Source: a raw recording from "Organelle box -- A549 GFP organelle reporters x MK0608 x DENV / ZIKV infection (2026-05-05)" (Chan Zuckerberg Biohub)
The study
Live A549 human lung adenocarcinoma cells, each well carrying one GFP organelle marker (SEC61B, TOMM20 or G3BP1) and one mCherry virus reporter, are imaged with dengue virus (DENV), Zika virus or no infection, and with MK-0608 (a blocker of viral genome replication) or its solvent DMSO.

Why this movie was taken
It is one of 16 fields of well B2, uninfected with DMSO, a control for the infected and drug-treated wells; it was not chosen for any event. Top left: GFP-SEC61B, endoplasmic reticulum (ER) marker, maximum projection that may not span the cells' whole depth. Top right: label-free phase, one plane. Bottom left: mCherry pAL40, a DENV infection sensor; from general knowledge, not the record, such sensors are anchored in the ER and move to the nucleus when cut by viral protease. Bottom right: merge, GFP green, mCherry magenta. Spinning-disk confocal, 0.353 µm per pixel. Four frames, 0, 6, 12 and 18 h after the first; cells can move, divide or detach unseen between them. Contrast is fixed, gamma 0.7; bright parts can saturate. Bleaching, drift and focus are uncorrected.

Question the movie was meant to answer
Without virus or antiviral, where are the ER marker and sensor signals, and do they or the cells' number, shape and arrangement change over 18 h?

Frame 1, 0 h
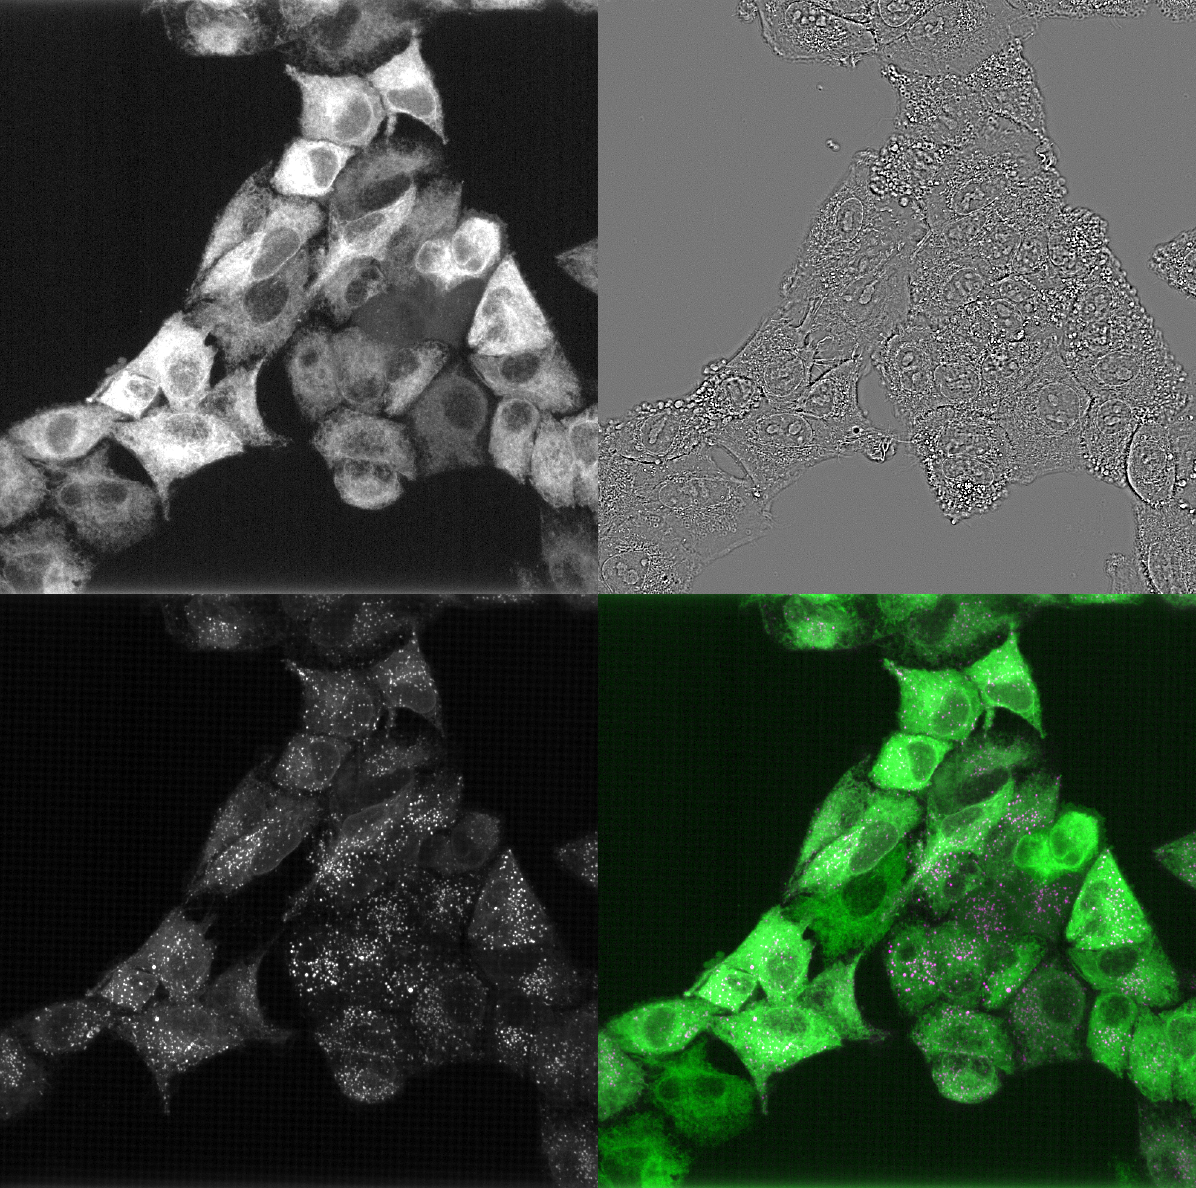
These A549 cells are uninfected, solvent-treated lung carcinoma cells that grow as an adherent epithelial sheet, and they set the baseline for how the ER and the virus sensor behave without dengue protease. SEC61B is part of the translocon, the channel that feeds new proteins into the ER, so its GFP tag traces the ER membrane, including the nuclear envelope. Here the ER fills the cytoplasm, with a denser rim around many darker nuclei. Cells differ widely in marker level, probably because expression of the construct varies and because rounder, thicker cells stack more ER into the projection; a few central cells show almost no marker.

The sensor, which should reach the nucleus only after viral cleavage, shows no nuclear accumulation: its diffuse signal over sampled nuclei is about half that over nearby ER. This haze fills the cytoplasm and rims several nuclei, as SEC61B does, so part of the sensor is probably ER-anchored. A second pool forms many puncta, often clustered beside nuclei, that do not follow the ER. They may be lysosomes, where mCherry keeps fluorescing (PMC3931630), or aggregates. Three ER-labelled cells in the left arm have neither haze nor puncta, which suggests that the puncta come from the sensor and are not general autofluorescence.

The cells form a connected, subconfluent island covering about 56% of the field. Most are spread, with visible nuclei and nucleoli; some are granular, and some edges bear small rounded blebs or vesicles. The coming 18 h will test whether uninfected cells proliferate, rearrange or redistribute either signal on their own.

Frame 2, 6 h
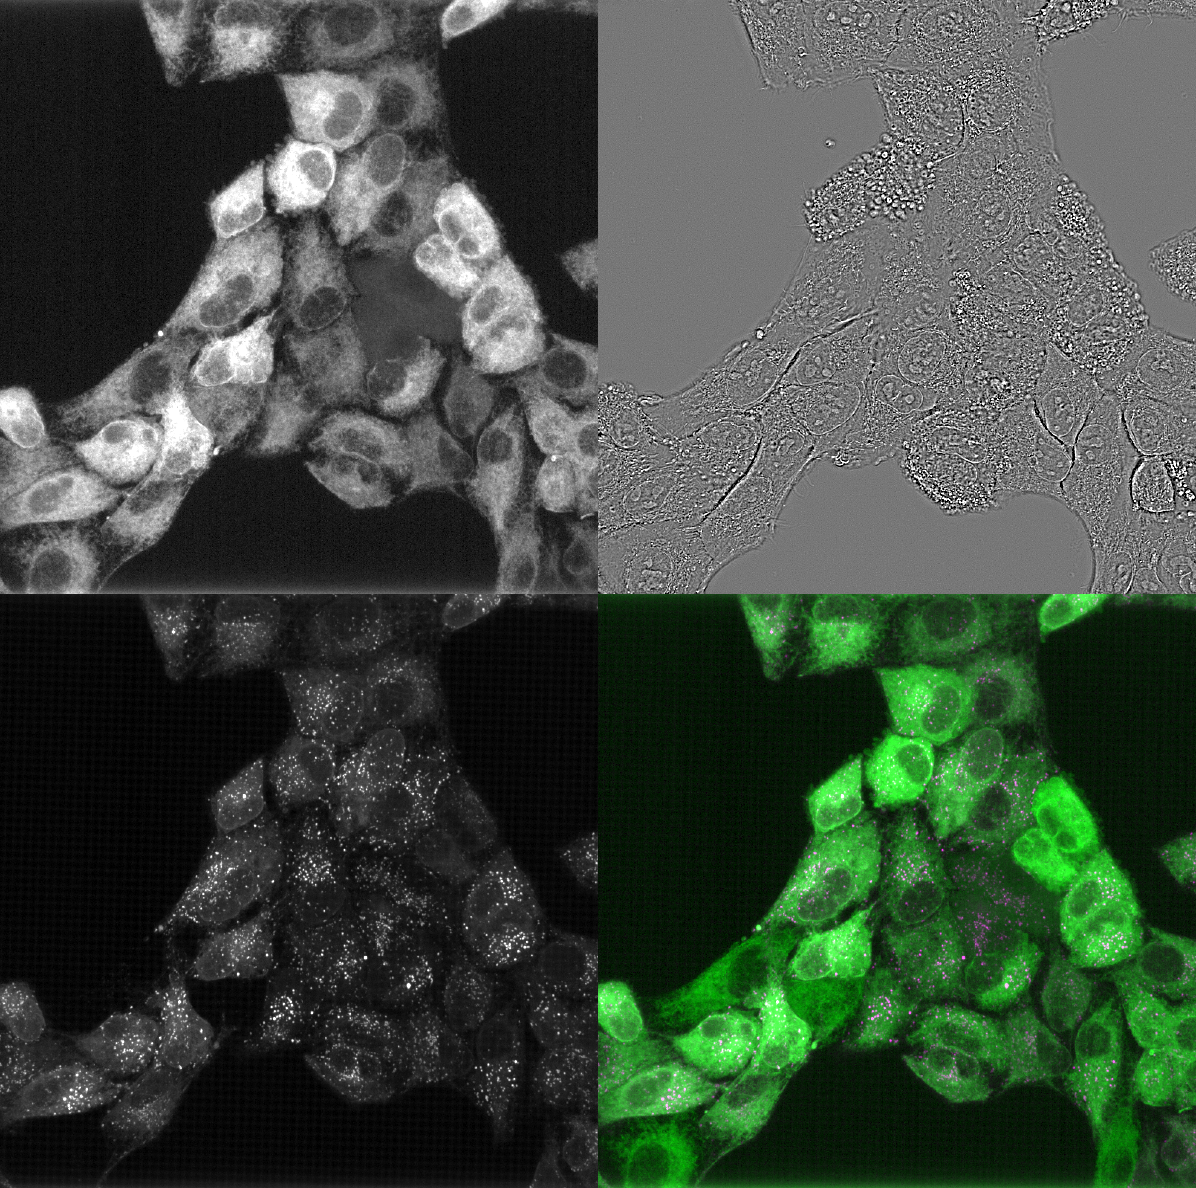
Over these six hours the uninfected island has rearranged by migration while staying connected. Cells of the left-hand arm and a puncta-rich cell at the edge of the central group now meet across most of the bare gap that separated them, and the sheet covers about 61% of the field. Several spiky cells have become broader or more compact, and much of the free edge now runs in smooth concave arcs, probably because spreading lamellae and contractile actin pull between adhesion sites. Blebs or vesicles persist on a few compact cells without visible cell loss there.

The ER-labelled cells that lack the sensor act as natural lineage tags. The left side held three and still holds three, but two now lie close together near the former gap, where there had been one, while the place held by another is occupied by sensor-bearing cells. Migration alone therefore accounts for the new neighbours, and they give no evidence of division. No cell is clearly caught in mitosis, although one domed, phase-bright cell near the right border shows no distinct nuclear gap in its ER and could be entering or leaving it.

The ER keeps its cytoplasmic spread and nuclear rims. The sensor still gives haze, nuclear rims and perinuclear puncta without clear nuclear accumulation, as expected without viral protease. Puncta remain abundant even in the central cells with little SEC61B, again arguing that they do not simply trace ER.

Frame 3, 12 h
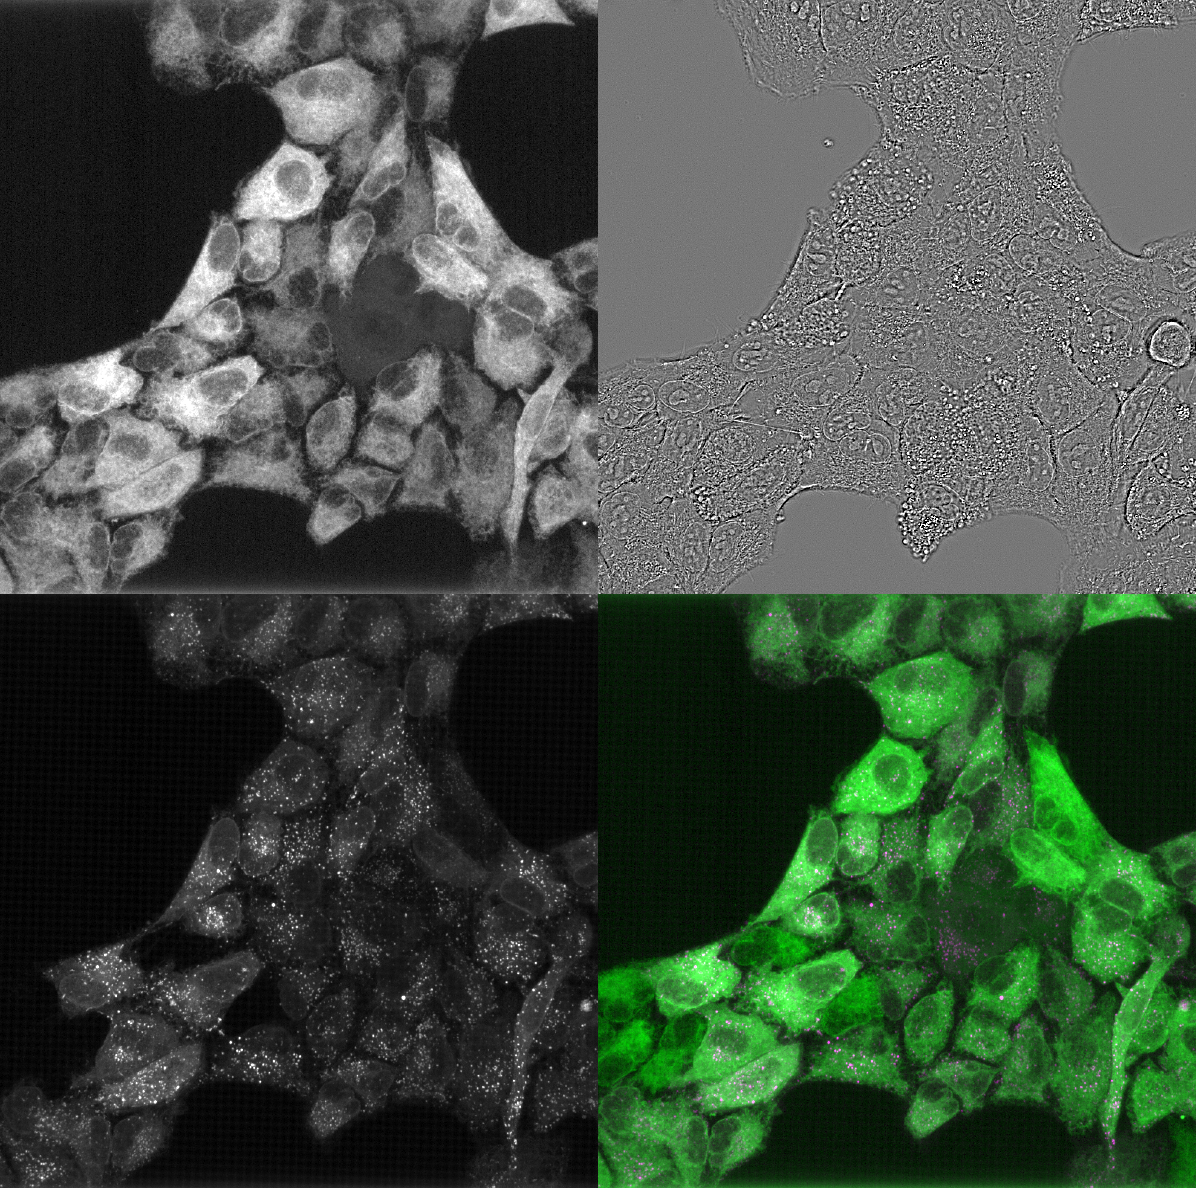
The uninfected sheet becomes denser, closing gaps while its cells continue to exchange places; it now covers about 68% of the field. The lower-left arm holds more, smaller cells and has spread over bare substrate, and a cell previously separate on the right now connects to the island. The ER-labelled, sensor-free cells on the left have gone from three to at least five, as expected if some divided unseen and passed on their lack of sensor, though cells also migrate in from outside the field. One cell on the right has rounded up with a smooth, refractile outline and no nuclear gap in its ER, as in mitosis, though no chromosome marker excludes early detachment or death. Beside it a very thin cell, roughly 70 µm long, lies stretched across its neighbours.

The two SEC61B-bright, sensor-poor neighbours have changed from compact to elongated, one drawn out along the concave free edge, consistent with spreading under tension. It still has the two-part nucleus it carried earlier. A vesicle-studded cell on the upper left edge is broader, if it is the same cell, and still carries vesicles, so they need not signal imminent death.

SEC61B still marks cytoplasmic ER and nuclear rims. The sensor keeps its haze, nuclear rims and puncta, with no clear nuclear accumulation: crowding and shape change alone do not mimic protease cleavage.

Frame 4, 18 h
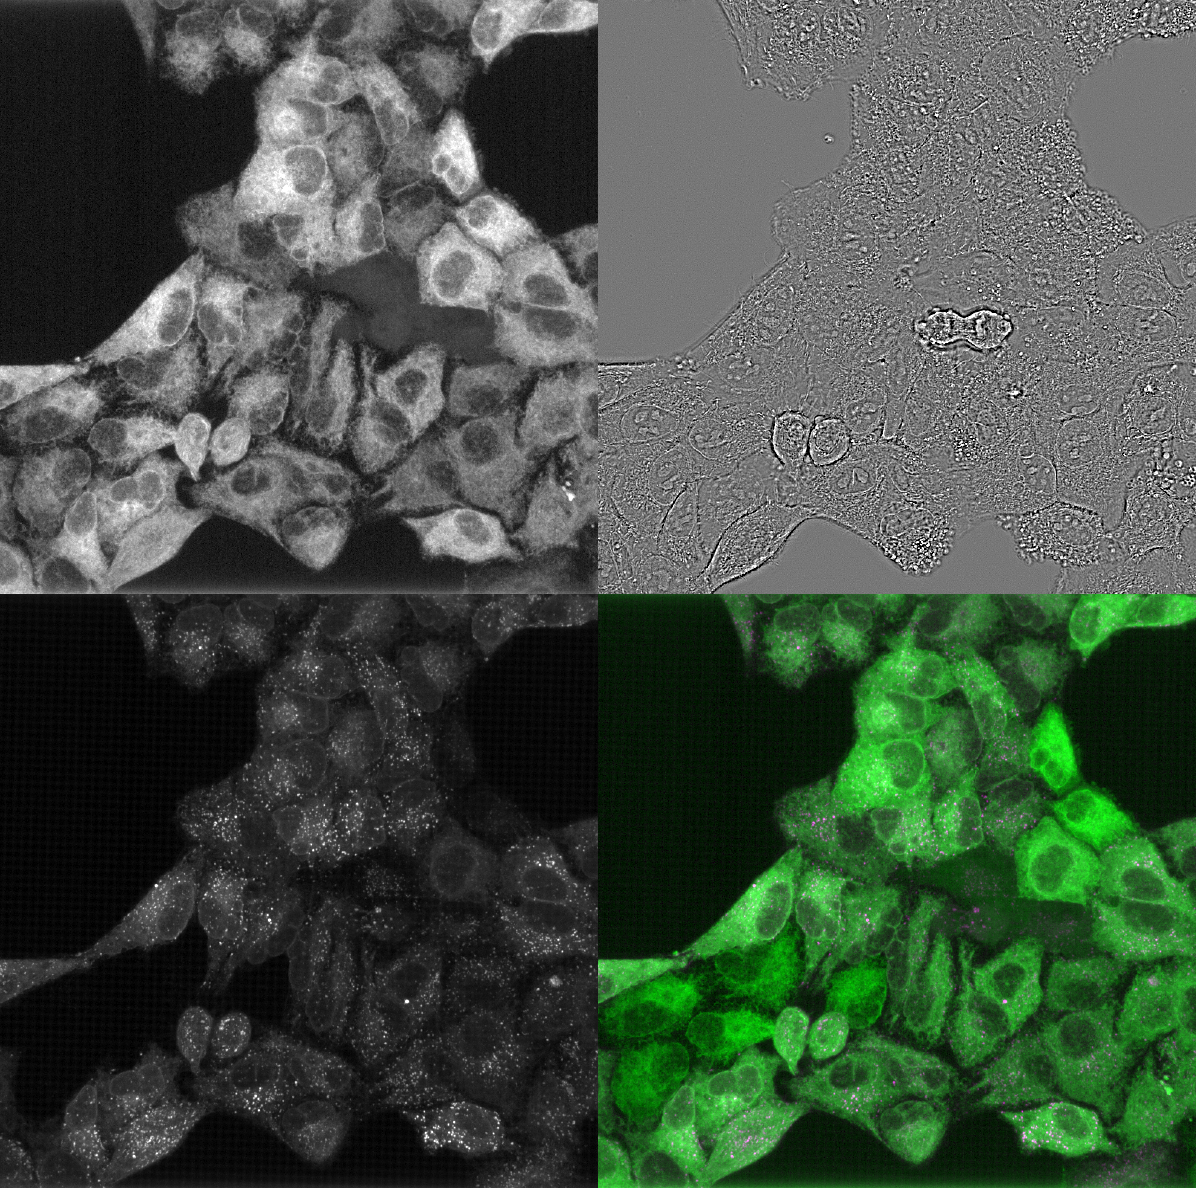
Division is now visible within the uninfected sheet. Near the centre, one cell has pinched into a refractile dumbbell about 34 µm long, the shape of cytokinesis, when an actomyosin ring cleaves the cell between the separated chromosome sets. It lies among the SEC61B-poor cells, so low marker expression has not stopped cycling. Farther left, two small, rounded neighbours with matching SEC61B and sensor levels are probably daughters not yet respread. The cell rounded at 12 h cannot be traced, so its fate stays open.

Three SEC61B-bright, sensor-poor cells lie at the right side where two lay. Two of them line the free edge and share the very low sensor level of the former edge cell; the third, just behind, matches its brighter neighbour. That fits division of the edge cell, though it was not seen. The sensor-free group on the left persists. Elsewhere cells have broadened, one has spread a lamella over bare substrate on the left, and the sheet now covers about 74% of the field.

The ER still fills the cytoplasm and rims nuclei. The sensor keeps its haze and rims without clear nuclear accumulation, even in the likely daughters. Its puncta have weakened: the brightest are about a third fewer than at 12 h, while the haze holds steady. Turnover or dilution of a punctate pool could do this, and uniform bleaching alone should dim the haze too unless synthesis refills it. The location of the sensor is therefore a firmer baseline than the strength of its puncta.

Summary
Uninfected A549 cells keep an epithelial island together through cell contacts while they migrate, spread and divide. SEC61B, part of the ER's protein-import channel, shows ER filling the cytoplasm and rimming the nuclei throughout. The sensor, presumably uncut without viral protease, stays as faint cytoplasmic haze with nuclear rims, plus many puncta.

At 0 h the island was loosely packed, with spiky, granular and spread cells, and covered about 56% of the field. By 6 h its left arm and central group had met, and much of the free edge ran in smooth arcs, probably under actomyosin tension. By 12 h the lower-left arm held more, smaller cells, including more that lacked the sensor, and one cell on the right had rounded, possibly in mitosis. At 18 h a central cell was pinched in two as in cytokinesis, two small, rounded neighbours were probably recent daughters, and the sheet covered about 74%. Neither signal clearly relocated as the cells changed shape and neighbours, but the puncta weakened late. With six hours between frames, most individual lineages remain inferred.

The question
The movie answers this partly. All four frames clearly place SEC61B in cytoplasmic ER and nuclear rims, and the sensor in haze, rims and puncta without clear nuclear accumulation; diffuse sensor over sampled nuclei is typically 0.5 to 0.65 of that over nearby ER. In U2OS cells with a similar ER-anchored reporter, mock-infected cells likewise showed no nuclear translocation (PMC9640912). Cell arrangement and shape do change: gaps close by 6 h, packing tightens by 12 h, and division is visible at 18 h. Cell number appears to rise, from roughly 40 to 55 nuclei by a rough count, but migration across the field border prevents a reliable growth rate; three other fields of this well also fill in. Intensity is a weaker baseline. The brightest puncta become about 40% fewer over 18 h while the haze does not fall, and the brightest SEC61B areas lose about a quarter of their signal. Bright puncta also thin out per cell area in the three other fields, whereas the SEC61B loss is not consistent there. Bleaching, dilution by growth, spreading or turnover could contribute. One field cannot separate solvent effects from normal behaviour or show how infected cells would differ.

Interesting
1. SEC61B and sensor levels vary independently: some SEC61B-bright cells have little sensor, several ER-labelled cells on the left have none detectable, and a central SEC61B-poor group has many puncta. This is clear. Heritable differences in construct expression are likely, and sensor-poor cells could be missed as infected. Clonal tracking, reporter-copy measurement and viral-antigen staining would test both.

2. Sensor puncta persist without infection and do not follow the ER pattern, while the diffuse sensor does. That is clear, but the identity of the puncta is not. Cells without the haze have almost no puncta, which argues against autofluorescence as the main source and leaves lysosomal mCherry or aggregates as likelier. Test with LAMP1 or LysoTracker, a protease-dead sensor and cells lacking mCherry.

3. A few cells seem to have lobed or multiple nuclei. A SEC61B-bright, sensor-poor cell on the right free edge shows a two-part nucleus at 0, 6 and 12 h, and a similar cell there has one at 18 h, so the state probably predates the movie and is not a brief overlap. It could reflect failed cytokinesis or faulty chromosome segregation, common in carcinoma lines. My confidence is moderate that the nucleus is divided and low about the cause. A DNA dye, a membrane marker, z-stacks and frames every few minutes would decide.

